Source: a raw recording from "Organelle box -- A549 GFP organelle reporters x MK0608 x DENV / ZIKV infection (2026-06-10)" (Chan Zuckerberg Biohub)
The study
Live human A549 lung adenocarcinoma cells carry a GFP organelle marker and an mCherry virus reporter. They are left uninfected or infected with the matching virus (dengue or Zika), with MK-0608, an inhibitor of viral genome replication, or its solvent DMSO.

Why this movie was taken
It is one field of the uninfected, DMSO control (well 07), for comparison with the drug and dengue wells. Top left: GFP-G3BP1, a stress-granule marker. Top right: label-free phase, one plane. Bottom left: mCherry pAL40, a dengue infection sensor; from general knowledge, such sensors are anchored in the endoplasmic reticulum and move into the nucleus once cut by viral protease. Bottom right: merge, GFP green, mCherry magenta. Spinning-disk confocal, 0.352 µm per pixel; only 4 frames, at 0, 6, 12 and 18 h after the first, so cells can move, divide or detach unseen. GFP is a maximum projection that may not span the cells' depth. Fluorescence has fixed contrast and gamma 0.7; bright parts can saturate. Bleaching, drift and focus are uncorrected. Fields of one well may overlap and are not independent replicates.

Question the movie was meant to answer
Without virus or drug, how are G3BP1 and the sensor distributed in the cells, and does either distribution, or the cell layer, change over 18 h?

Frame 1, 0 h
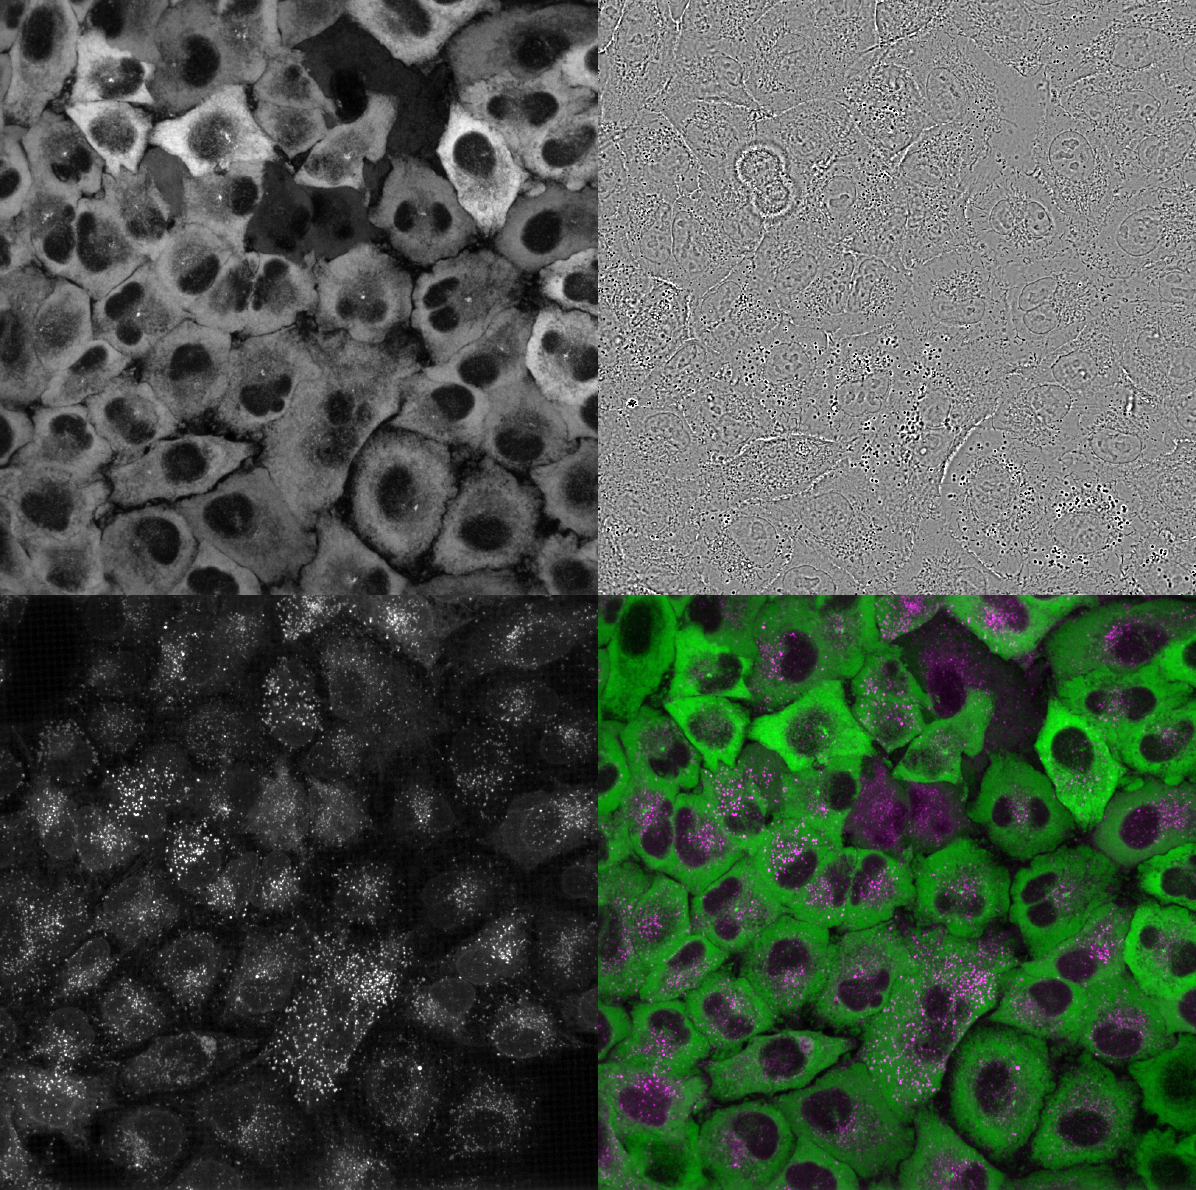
These lung carcinoma cells form a nearly closed epithelial sheet and, with neither virus nor drug, show what the two reporters look like at rest. G3BP1 is an RNA-binding protein that, in other work, stays dissolved in the cytoplasm while translation runs, then promotes stress granules once mRNAs are released from polysomes (PMC10824102). Here it is diffuse through the cytoplasm and largely excluded from the nuclei, with only one or a few small bright specks in some cells, often near the nucleus. These are too sparse for a general stress response, and their identity is unknown. Expression varies, and a few cells have very little GFP-G3BP1.

The dengue sensor should stay anchored in the ER unless viral protease cuts it. A faint diffuse pool fits this: it is strongest in a thin rim around the nuclei, as expected of ER continuous with the nuclear envelope. Nuclear interiors are not empty, but about as dim as the outer cytoplasm, probably from membrane above and below them. Most of the bright signal instead sits in puncta beside the nuclei. These are probably lysosomes, where mCherry stays fluorescent in other work (PMC3931630), though aggregates would look similar. One cell at the edge carries G3BP1 but almost no sensor.

Several cells have paired or lobed nuclei, suggesting past incomplete divisions. One rounded doublet in phase may be a dividing pair, since the G3BP1 profile there shows no nucleus, or cells loosening from the sheet. The later frames will test whether this baseline holds.

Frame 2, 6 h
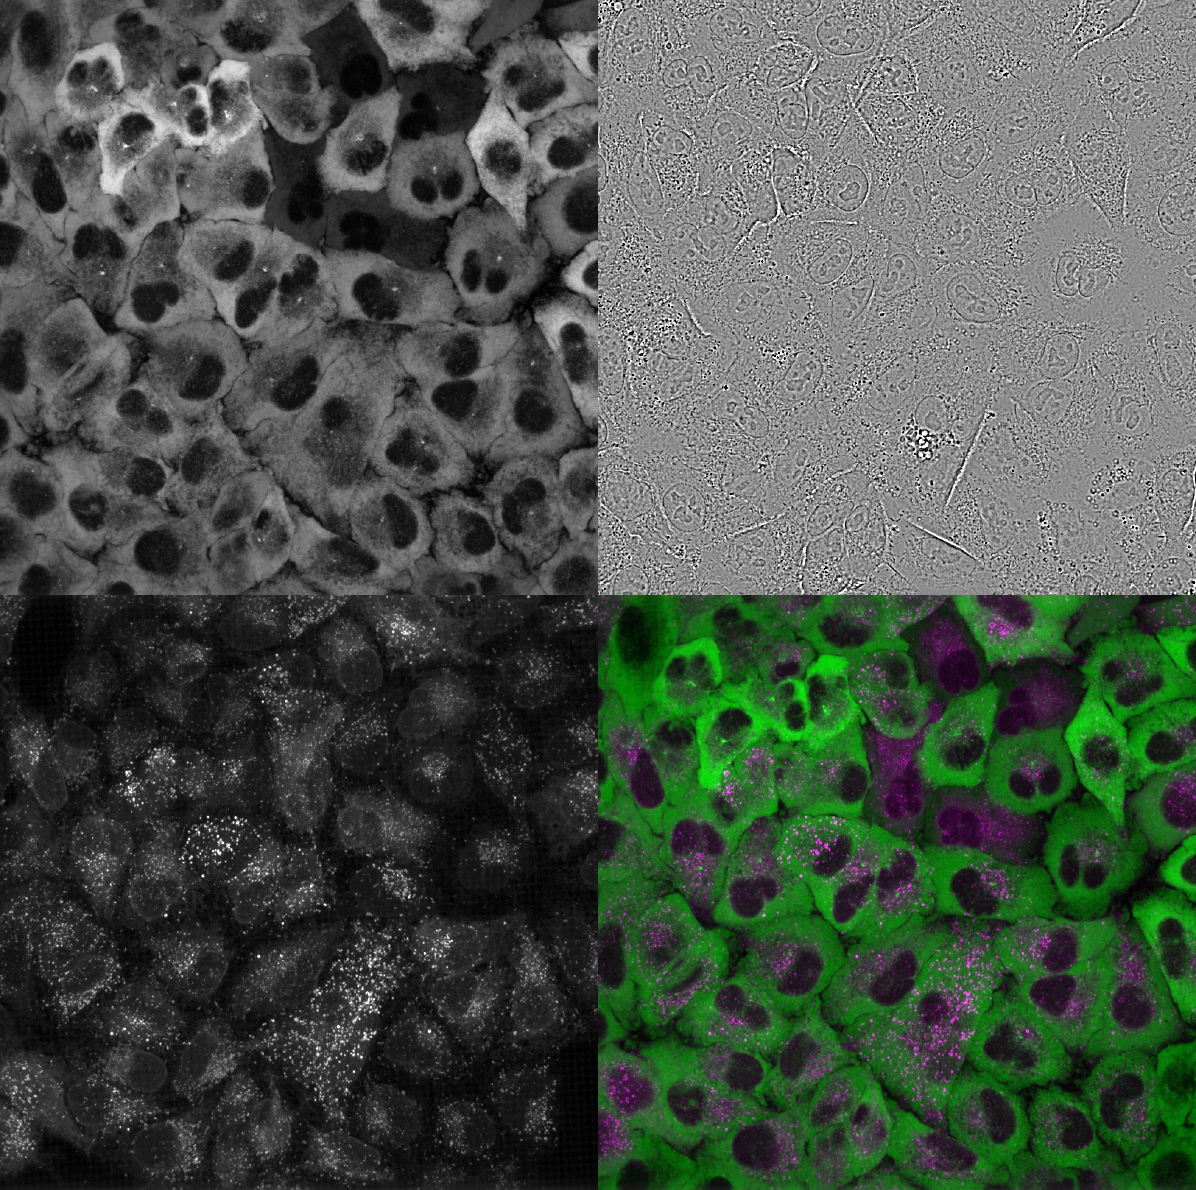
The uninfected sheet is rearranging and probably dividing, without assembling stress granules. Cells have shifted and spread, and the dark gaps that ringed the two rounded-edged cells low in the field have largely closed, as expected of motile cells settling against their neighbours. Four low-GFP-G3BP1 cells now cluster where I count about three, and three neighbouring high-G3BP1 cells have become at least four, two of them small and pressed together. Unseen division would explain both, though cells moving in could too. The rounded doublet is gone; two flat cells now meet along a bright border at its place, so it probably re-spread as daughters rather than floating away.

G3BP1 remains diffuse and excluded from nuclei, so there is no sign of widespread granule assembly. The few specks again sit beside nuclei or between paired ones, for example in the binucleate cells. That position suggests a centrosome-associated structure, though this is a guess.

The sensor remains punctate, including in the large cell filled with bright puncta. Phase shows that this cell has more than one nucleus, with a knot of swollen vesicles between them, so it may be an old polyploid cell. Nuclei across the sheet keep a faint interior signal inside a brighter rim, no stronger than the cytoplasm. Nothing suggests sensor cleavage.

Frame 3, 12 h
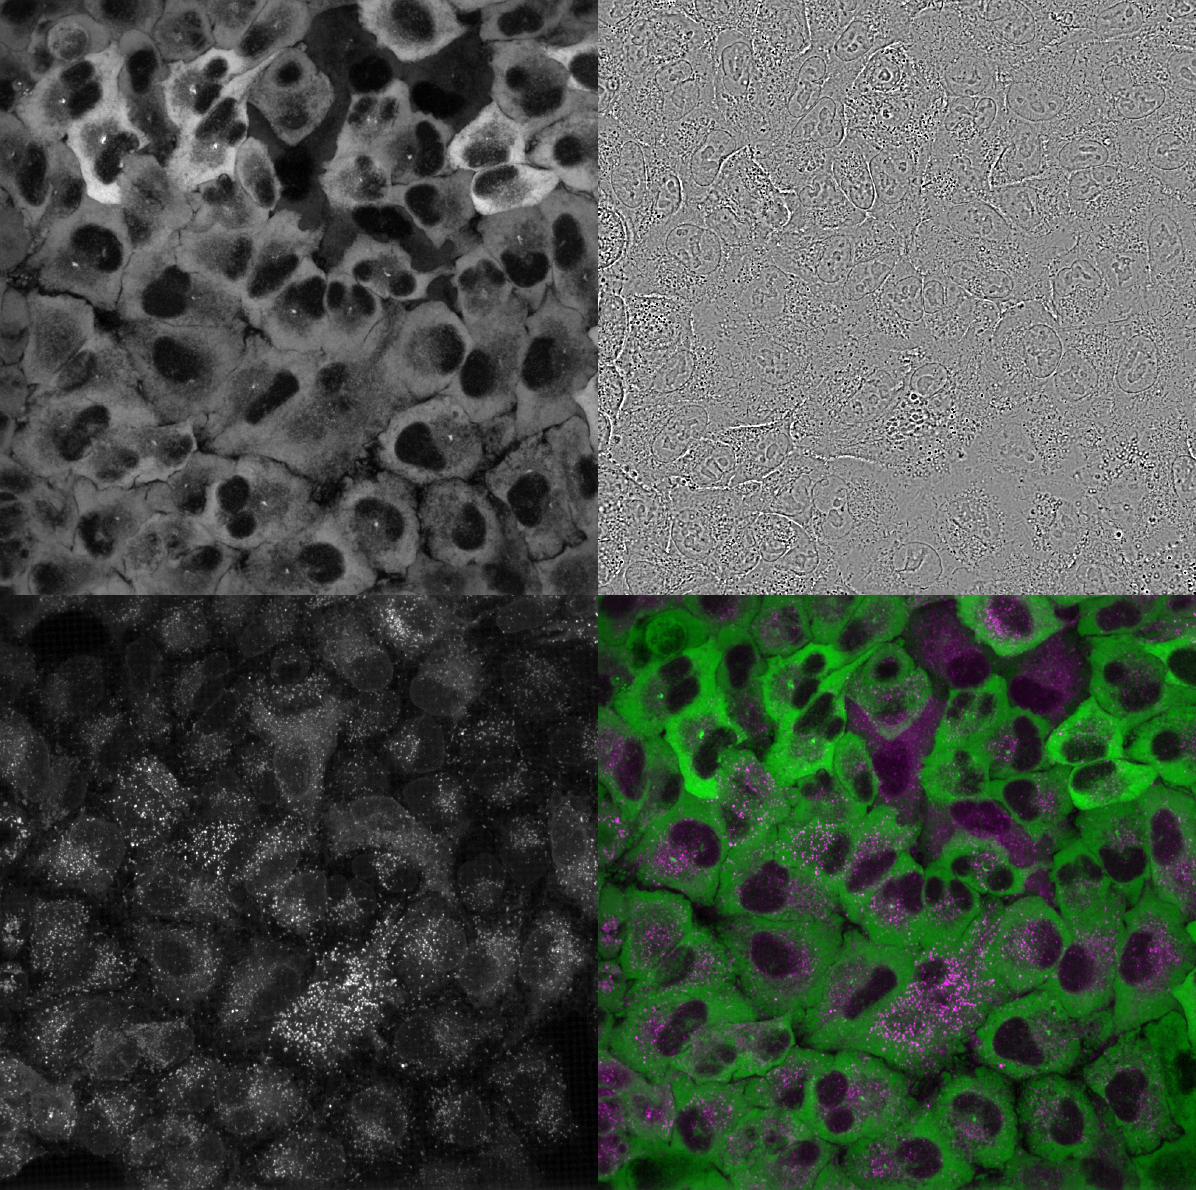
The uninfected sheet is still proliferating and reshuffling, with no sign of stress granules. The bright, spindle-shaped G3BP1 cell beside the low-expressing group has given way to two touching cells of similarly high expression, each with its own nucleus. They are probably its daughters, since both would inherit its G3BP1, though that division went unseen. At the edge of the field, another division may be caught under way: two rounded cells meet at a cleft, each with a dark bar that excludes G3BP1 and a matching cluster of sensor puncta, as expected of separating chromosome sets in late mitosis. A domed cell beside them has G3BP1 throughout and no nuclear shadow, so it may be mitotic too. The low-G3BP1 cells are squeezed into irregular shapes between neighbours, while gaps reopen lower down.

G3BP1 remains diffuse in the cytoplasm of flat cells. Its specks are still one or a few per cell, mostly beside nuclei; that persistence fits a stable structure better than stress granules, but does not identify it.

Sensor puncta have drawn closer together in the large, heavily loaded cell, which has itself become narrower. Its phase-visible vesicles are still clustered beside its nuclei, but they fill only part of the puncta cloud, so they say little about what the puncta are. Faint signal over nuclei is no brighter than their cytoplasm, so there is still no clear sensor cleavage.

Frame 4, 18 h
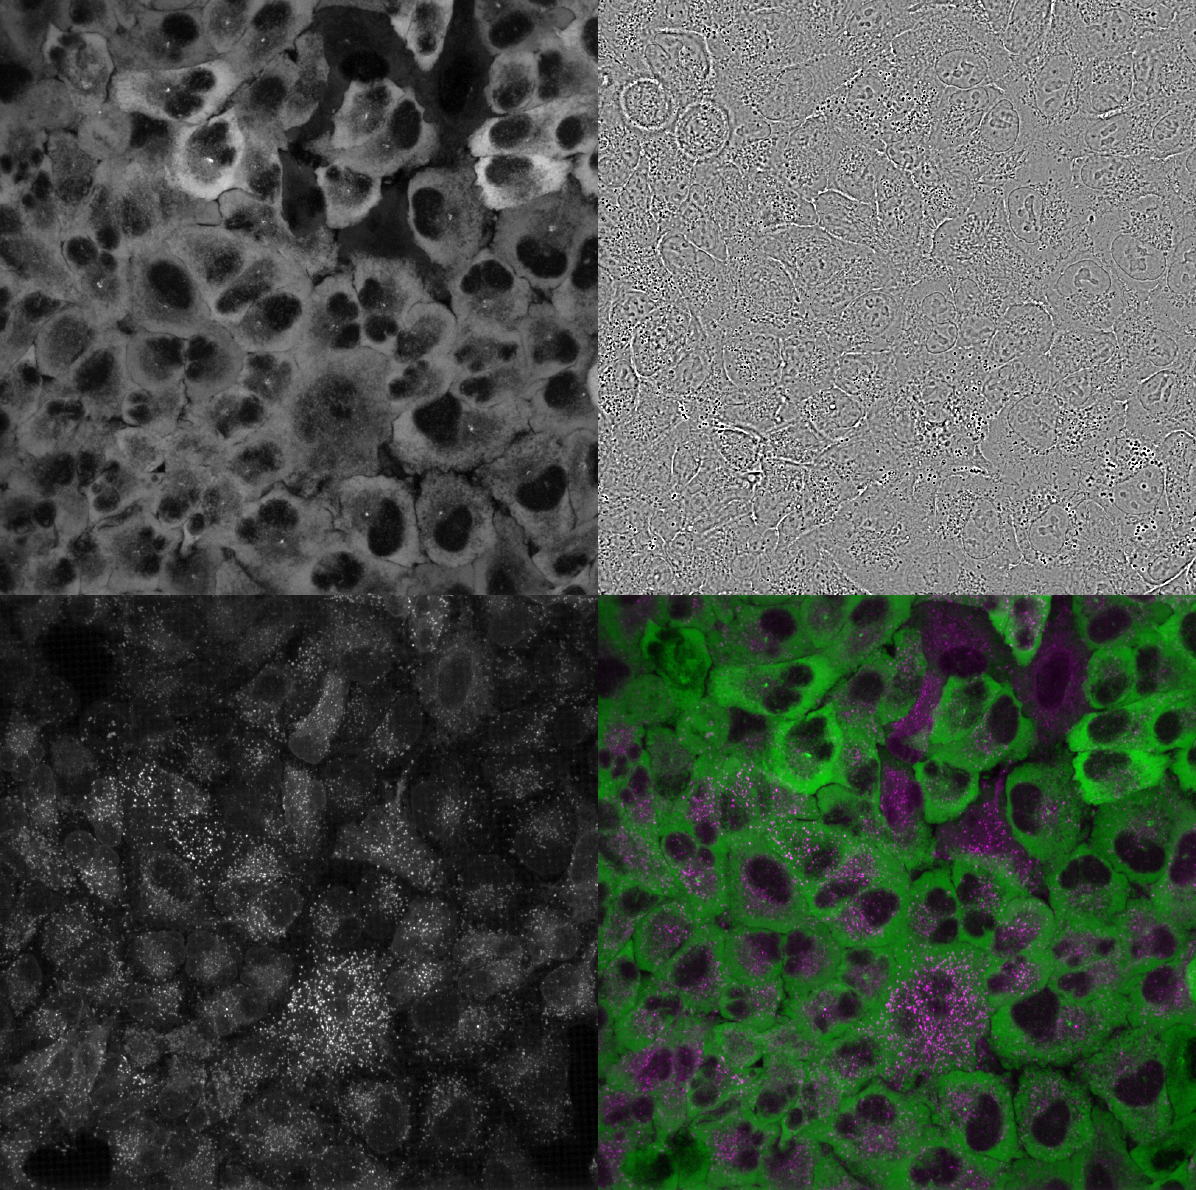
The uninfected sheet keeps renewing itself, and over 18 h neither reporter has relocated. Small cells are now packed tightly, especially low on one side. Two neighbouring round cells about 18 µm across have appeared with bright phase rims. G3BP1 fills both without a nuclear shadow, and in one a dark bar crosses the middle. They are probably separate cells in mitosis, the bar being chromosomes at metaphase after the nuclear envelope has broken down; their different sensor contents argue against a daughter pair. The two high-G3BP1 cells I took for daughters remain side by side, and neighbours have wedged between the low-G3BP1 cells.

Lobed or multiple nuclear shadows look more common in the crowded corner, perhaps from faulty divisions as the culture proliferates. Without a DNA label, overlapping cells or cells that moved in could explain this.

G3BP1 stays cytoplasmic in flat cells and its specks remain sparse, so there is no widespread stress-granule assembly. In the heavily loaded cell, the sensor puncta now form a rounder cloud around clustered nuclei. They remain closer together than at 0 or 6 h, so the tightening at 12 h has persisted while the cell changed shape. Nuclei still show only faint interior signal within a brighter rim, giving the baseline against which dengue-driven relocation can be judged.

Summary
These A549 cells form a crowded, motile and proliferating epithelial sheet. In other work, G3BP1 stays dispersed while translation proceeds and promotes stress granules when mRNAs leave polysomes (PMC10824102). At 0 h it already fills the cytoplasm, largely avoids nuclei and forms only sparse specks. The sensor shows a faint ER-like pool with a rim around each nucleus, but mainly perinuclear puncta, probably endolysosomes that retain mCherry.

By 6 h the cells have moved, two flat cells lie where a rounded doublet was, and gaps around two cells low in the field have narrowed. By 12 h two adjoining cells with high G3BP1 stand where there was one, probably daughters of an unseen division, and an apparent late-mitotic pair lies at the edge. At 18 h more, smaller cells crowd one side, and two new round cells without nuclear shadows are probably in mitosis.

Through all this, G3BP1 forms no new granules. Sensor puncta regroup within individual cells; in one large cell they draw closer by 12 h and stay so at 18 h, in a rounder cloud, without clear nuclear accumulation.

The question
Without virus or drug, G3BP1 is cytoplasmic with rare specks, often beside nuclei, and the sensor is mostly punctate around nuclei whose interiors are about as dim as the diffuse cytoplasm. Neither general distribution changes over 18 h, but the layer rearranges and becomes more crowded in places, while gaps close and reopen. G3BP1 signal falls by about a fifth, and sensor puncta dim while the diffuse signal rises slightly, so the punctate share slips from about 28 to 24%. Two other fields of this well show the same trends; bleaching, turnover or crowding could cause them. The movie answers the question partly. It clearly shows no widespread, lasting granule assembly at the four sampled times. Granules that formed and dissolved between frames would be missed. Faint signal over most nuclei is probably out-of-focus ER, so slight entry cannot be excluded, but it is far from a dengue-infected field of this experiment, where nuclei come to outshine their surroundings more than tenfold. One field also cannot represent the well, or show what MK-0608 does.

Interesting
Lobed or multiple nuclei are common and seem more frequent at 18 h. Failed cytokinesis or mitotic slippage, perhaps aggravated by imaging light, could explain this. I am fairly sure of the lobed shapes, but not of the increase, because cells overlap and a rough measure of nuclear shape did not rise. A DNA label, frames every few minutes and an unilluminated control would test it.

One large cell with more than one nucleus stays packed with sensor puncta from 0 to 18 h without visibly dividing. It could be a senescent polyploid cell with enlarged lysosomes, or simply a high expresser. My confidence in senescence is low. LysoTracker or LAMP1, senescence-associated β-galactosidase and EdU would separate these.

Low-G3BP1 cells carry smoother sensor signal than many neighbours at all four times, with a diffuse level roughly 25 to 50% higher. They may be a lineage with different transgene expression, or lower G3BP1 may accompany different sensor turnover. I am moderately sure of the association here, but the two other fields did not reproduce it consistently, which favours a local lineage. Sorting by GFP and measuring sensor RNA, cleavage and degradation would test it, as would varying G3BP1 dose.

